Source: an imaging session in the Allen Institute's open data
# Inhibition in the visual cortex of a mouse that brakes at most pictures

This mouse answered its visual task with its tongue, but its legs gave the answer away first. It ran for most of an hour while pictures flashed beside it, slowed at most flashes, and came to a full stop when it was going to lick. The inhibitory neurons of its primary visual cortex therefore passed between running and standing hundreds of times, often within a second.

While the mouse ran, those neurons took turns. One group answered each picture, and another, concentrated near the surface, climbed during the blank between pictures. When the mouse stopped to drink, nine cells in ten fell together and the climbing all but vanished. On a real change of picture, the inhibitory cells signalled the change about 0.1 s before the running speed did. On a mistaken lick they had no such lead, and showed almost no sign of a change that was not there.

## The circuit and the experiment

Other work divides cortical inhibitory neurons into a few families. Parvalbumin cells inhibit the bodies of excitatory neurons, and somatostatin cells inhibit their dendrites. VIP cells mainly inhibit other inhibitory cells, especially the somatostatin family. Layer 1, roughly the top 100 µm, holds further types that deliver prolonged inhibition to the tips of dendrites (Abs et al., 2018, Neuron).

Here the calcium indicator jGCaMP8s was expressed across these families in a four-month-old male. Two-photon imaging followed 539 cell bodies about 11 times a second, at eight depths from 42 to 308 µm under a patch of cortex 400 µm wide. The recording does not tell which family any cell belongs to, so every family name attached to these cells below is a guess. Activity is given as the percentage rise of fluorescence above a cell's baseline (ΔF/F). Zero means baseline and need not mean silence.

The mouse was in training on a change-detection task with eight natural pictures. One picture flashed for 250 ms, followed by 500 ms of grey, over and over. Licking within 0.75 s of a change of picture earned water, and licking early postponed the change. No flashes were left out at this stage. A "new image" below is simply a different member of the same eight.

The mouse caught 123 of 136 scored changes (90%), with a median delay of 0.53 s. It was also impatient. It licked at 19% of the repeats that it met while running, and at 10 of the 20 sham changes that it waited long enough to reach.

## 1. The decision shows in the legs

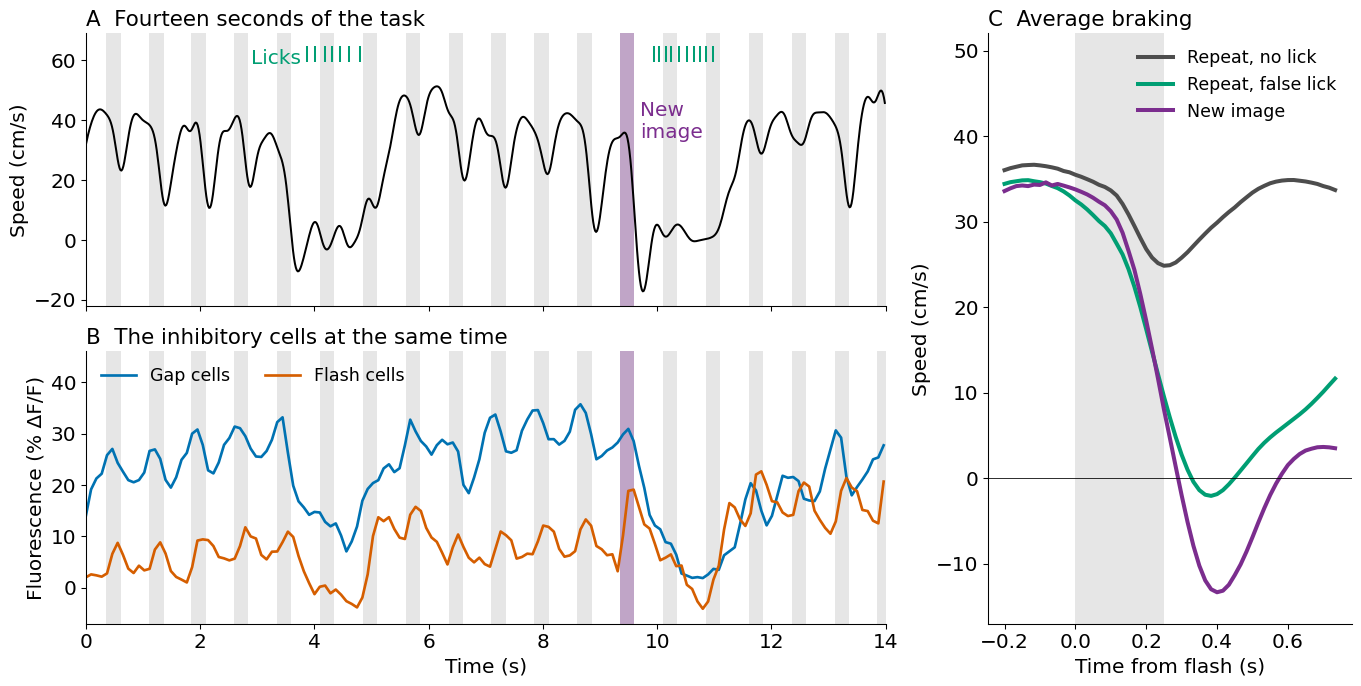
Grey bars in the figures mark flashes. The mouse ran 78% of the time, and 98% of its licks came at or near a standstill. Even on the 2,492 repeats that it ran through without licking, its speed dropped from 36 to 25 cm/s within a quarter of a second and recovered before the next flash. Seventy percent of those flashes slowed it by more than 5 cm/s. Before a false lick it braked to a halt. After a real change it braked so hard that the wheel briefly turned backwards, at 14 cm/s on average.

The size of the routine brake depended on the picture, ranging from 4 to 15 cm/s. The pattern across pictures held between the two halves of the hour (correlation 0.88).

A plausible reading is that each flash launches the first part of a response, which is then completed or cancelled. A reflex slowing to the flash could also contribute. Either way, movement in this animal is locked to the stimulus, and any rhythm in its cortex might come from either.

## 2. Two groups of inhibitory cells take turns, at different depths

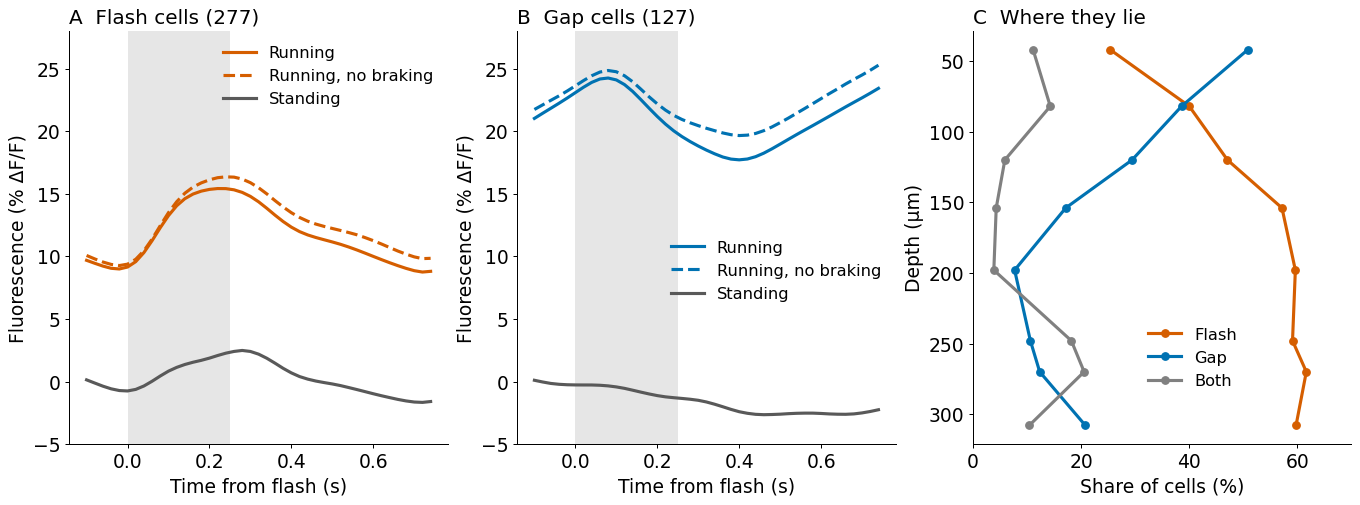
Of the 539 cells, 277 (51%) rose during the picture, by a median of 4.8% ΔF/F. I call these flash cells. Another 127 (24%), the gap cells, climbed through the grey interval by a median of 3.7%. They peaked about 0.1 s into the next picture and then fell. Sixty-one cells did both and 74 did neither. With flash times scrambled, at most three cells qualified, and virtually every flash or gap cell picked out in the first half hour still rose at the same phase in the second. The groups are two ends of a continuum, with no empty space between them.

Depth shifted the balance. Gap cells made up 51% of the cells at 42 µm, only 8% at 198 µm, and 21% at 308 µm. Flash cells were 25% of the top plane and about 60% of every plane from 154 µm down. The balance of inhibitory activity thus tips with each cycle, favouring the deeper cells during the picture and the superficial ones during the blank.

The obvious suspicion is that gap cells merely follow the mouse as it speeds up again. For the most part they do not. On 305 flashes when speed stayed nearly constant, their average climb was 4.3%, the same as on running flashes overall, although those at 248–308 µm lost about 30% of theirs. Flash cells kept their response too (6.9% against 6.3%). Nor was the climb stray light from neighbouring fibres, because the tissue around gap cells did not climb.

Gap cells resemble the VIP cells described in this task, which ramp up between familiar pictures and are suppressed by them (Garrett et al., 2020, eLife). VIP and somatostatin cells inhibit each other and prefer weak and strong contrast respectively (Millman et al., 2020, eLife). A likely mechanism is that each picture drives somatostatin and parvalbumin cells, which push the gap cells down until the picture goes away. The many gap cells at 42 µm probably include layer 1 types as well.

Whether the climb is simple release from inhibition or an expectation of the next flash remains open. In the 20 s of grey after the final picture, gap cells averaged 54% ΔF/F, against 25% just before at a similar running speed, while flash cells were unchanged. But in the 20 s of grey before the first picture they averaged only 22% during running, about their usual level in the task. A blank screen alone was therefore not enough for the surge, which may have been a reaction to the pictures stopping.

## 3. Stopping turns nearly the whole population down, even during reward

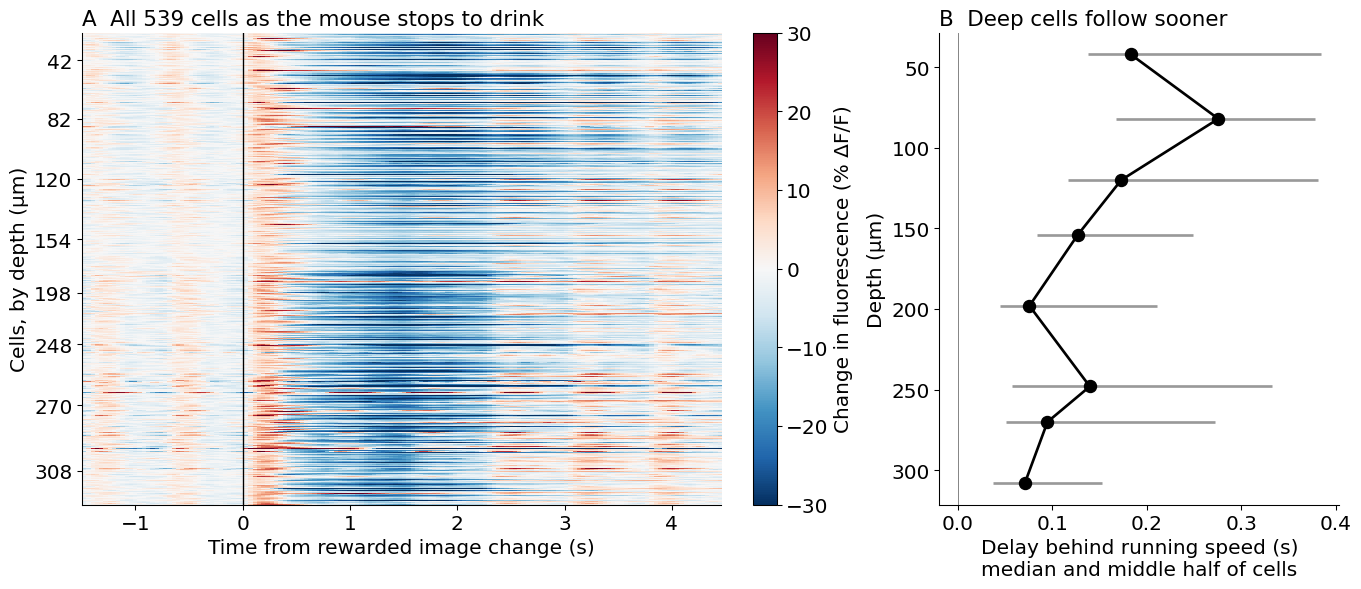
A caught change brought a brief burst of activity, followed by a collapse as the mouse stood for about two seconds to drink. Between 1.1 and 1.85 s after the change, 481 cells (89%) were reliably below their earlier level and only five were above it. The population mean fell from 16% ΔF/F to about 1%. The fall involved 98% of gap cells and 83% of flash cells, and it was equally widespread at the top, middle and bottom of the imaged column.

Water was not needed. Thirty long stops without reward lowered largely the same cells (correlation across cells 0.85), though by 9 points instead of 14. Licking was not needed either, since 114 near-stops without a lick lowered the population by 3 points within the same flash cycle. A shift of focus could dim many cells at once, but is unlikely to be the main cause. The fall kept deepening for about a second after the wheel had stopped, and was several times larger when a cell had just been active than when it had been at baseline. The surrounding tissue dimmed too, but 89% of cells still fell after all of its glow was subtracted.

Standing changed the rhythm as well as the level. Across 199 flashes seen at a standstill, flash cells still responded, at about 40% of their running strength. The climb of the gap cells shrank from 4.3% to 0.1%, or to 0.8% after allowing for the general downward drift.

Running is known to raise activity in all three major inhibitory families during visual stimulation (Pakan et al., 2016, eLife). The likely cause of the collapse is withdrawal of that shared drive, whether it arrives through neuromodulators or through the excitatory network. Gap cells may need that drive in order to have anything to recover towards.

Two results differ from published ones. Garrett and colleagues found VIP ramps in stationary mice too. This mouse was rarely at rest when it stood, as it was licking around 88% of those flashes. Yet the climb was also missing on about 20 standing flashes with no lick nearby, so licking alone probably does not explain the difference. Reward has also been found to excite most VIP cells across the cortex during early learning of an auditory task (Szadai et al., 2022, eLife). Here only 11 cells rose between 0.25 and 0.6 s after the rewarded lick. Any reward signal was either weak, perhaps because the water was expected, or hidden by the stop.

## 4. Deep cells follow running sooner than superficial ones

The fall and recovery did not reach all depths at once (panel B above). Among 388 cells that clearly tracked speed, and with the flash rhythm set aside, fluorescence trailed the wheel by a median of 0.09 s at 248–308 µm, 0.15 s at 120–198 µm and 0.25 s at 42–82 µm. Individual cells overlapped widely and neighbouring planes were not always in order, but the broad ordering appeared in both halves of the session. It was not a timing error between planes, because the visual response to a changed picture reached half its height at about 80 ms in all three depth ranges.

Gap cells carried most of the difference. Superficial ones trailed by 0.28 s and deep ones by 0.07 s, while flash cells at those two depths were alike (0.11 and 0.09 s). So cells with the same rhythm may be of at least two kinds. My guess is that deep gap cells receive fast synaptic input related to movement, while superficial ones follow a slower arousal signal. Slower clearance of calcium from the superficial cells could produce some or all of the same delay.

Speed was spread thinly over the population. Twenty randomly chosen cells accounted for 45% of its flash-to-flash variance in held-out stretches of the session, and all the cells together for 78%.

## 5. A changed picture more than doubles the inhibitory response

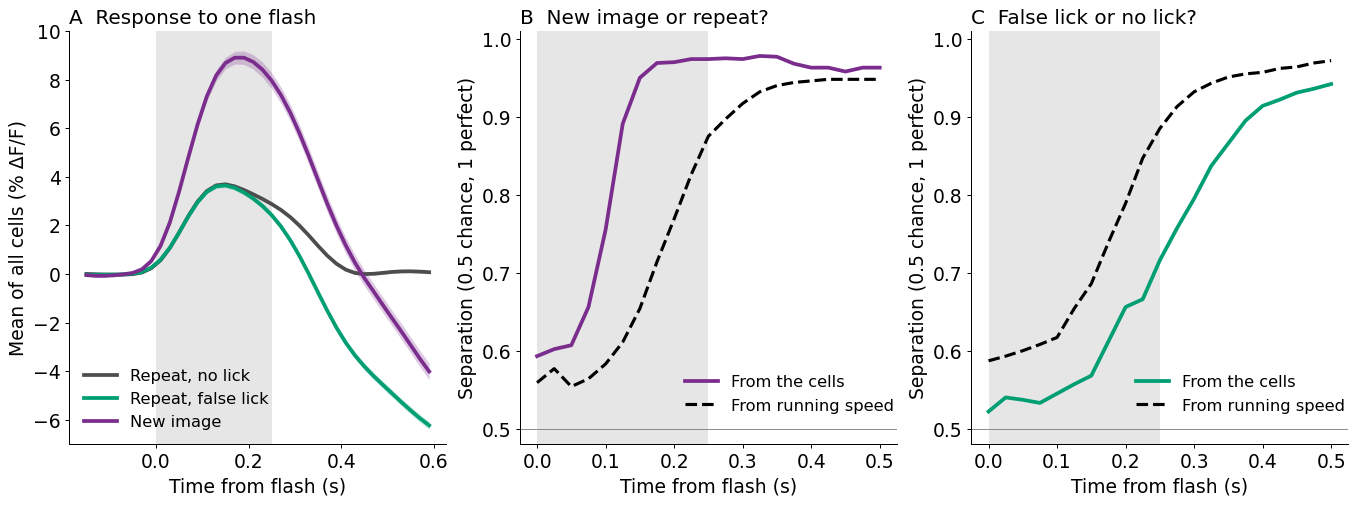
Averaged over all cells, a repeated picture raised fluorescence by 3.5% in the first quarter second. A new one raised it by 8.1%. The gain was two- to threefold for each of the eight pictures. In all, 265 cells (49%) responded reliably more to a change and just one responded less. They included 61% of flash cells and 32% of gap cells, so a change recruits even cells that the repeated picture holds down.

Single flashes could be told apart. On a scale where 0.5 is chance and 1 is perfect, the population separated changes from repeats at 0.98 on held-out flashes. Forty random cells reached 0.89. The rise in the plain average of all cells reached 0.94, against 0.75 for its absolute level, so most of the signal lay in a shared jump from the moment before.

The signal came too early to be a result of braking or water. The cells passed a separation of 0.8 at 0.11 s after the picture appeared. Running speed passed it at 0.21 s, and the tongue arrived about 0.3 s after that. False licks, which involved similar early braking, brought no such enlargement.

The probable mechanism is adaptation. Inputs driven by the repeated picture weaken, and a different picture arrives through fresh ones. A model built on depressing synapses reproduces both neural responses and mouse errors in this task (Hu et al., 2021, PLoS Computational Biology). Inhibitory cells that pool many excitatory inputs would turn such picture-specific adaptation into a general signal that something has changed.

## 6. False licks carry almost no false change signal

If the mouse licked by mistake because its visual cortex had mistaken a repeat for a change, those repeats should have evoked large responses. They did not. On 579 repeats that drew a lick, the early response was 3.4%, against 3.5% on repeats that drew none. The detailed pattern across cells moved only 7% of the way from a typical repeat towards a typical change.

The cells also lost their lead over the legs (panel C above). Running speed gave away a coming false lick at 0.21 s, using the same 0.8 criterion. The cells did so at 0.30 s, as their activity began to fall with the stop. That delay is only one imaging frame, and calcium is slow to report a fall, so their firing may have dropped together with the braking.

Most missed changes still reached this patch of cortex. A criterion on the pattern across cells that only 5% of repeats exceeded was passed by 86% of changes, and by 9 of the 13 changes that the mouse missed. The average response on misses was intermediate, at 5.6%. Four of the 13 look like late answers, however, with a lick 0.8–1.1 s after the change, three of them after hard braking. Only a handful of trials therefore show a change that was registered here and not acted on.

The cells were not wholly unrelated to errors. That same criterion was passed on 9% of false licks and 4% of ignored repeats, so a small minority of errors may have been sensory. Activity before the flash mattered a little too. With picture, speed and time since the last lick allowed for, the mouse licked on 27% of repeats when gap cells were in their most active fifth, and on 17% in their least active fifth. Flash cells showed nearly the same relation, which suggests general arousal.

Most false licks look like impatience or timed guesses arising elsewhere. Their probability grew from 9% on the second flash after a lick to about 30% from the seventh onwards, which suits a task where changes came only after about 3 s without licking. The excitatory cells and the rest of the visual field went unrecorded, however, and could hold an error signal that these cells lack.

## 7. Broadly tuned cells make a precise and stable picture code

These cells were far from sparse. The median cell began about one detectable calcium event per second, typically of 4% ΔF/F, and its largest tenth of events supplied only 30% of its total. In a given flash cycle 58% of cells had an event while the mouse ran, and 19% while it stood. The typical flash cell responded to six of the eight pictures. On a sparseness scale from 0 (equal activity for all pictures) to 1 (one picture only), the median was 0.22, and only 27 cells exceeded 0.5.

Yet the activity level of 474 cells (88%) depended on the picture, and as many did after allowing for running. Gap cells were tuned about as often as flash cells. Preferences were uneven, with one picture the favourite of 40% of tuned cells. This may reflect what that picture placed in the small region of visual space that these neighbours share.

Twenty random cells identified a repeated picture on 67% of held-out flashes, 80 cells on 93%, and all cells on 99%. Chance was 12.5%, and running alone gave 18%. Tuned cells kept their profiles between the two half hours (median correlation 0.88, against 0.92 for interleaved samples), and 61% kept the same favourite (against 68%). A readout learned in the first 15 minutes was 98% correct in the last 15. The likely basis is that each cell pools a fixed, somewhat biased sample of excitatory inputs.

Part of this accuracy comes from calcium building up over repeats, since 80 cells reached only about 70% from the fresh calcium events of one flash. At the first flash of a new picture, the fluorescence level still named the old picture 94% of the time, whereas fresh events named the new one 98% of the time. The apparent memory is probably mostly leftover calcium. A weaker true trace cannot be excluded, because in the following gap the mouse stopped and too few events remained to name either picture. Fresh events identified the picture on 99% of running flashes but on 65% of standing ones, although events are also harder to detect while fluorescence is falling.

## What this session suggests

In this one mouse, on one day, inhibition in the upper visual cortex carried three things together. Its overall level followed running, its alternation between depths followed the flashes, and its pattern across cells named the picture. A change of picture briefly raised the whole, ahead of the animal's response, while the animal's false licks left little early trace.

Pupil size was not available, so running cannot be separated from the arousal that goes with it. A single session also cannot show whether the ramps or the braking were learned. The clearest prediction is that molecular identification would find superficial and deep gap cells to be different cell types.

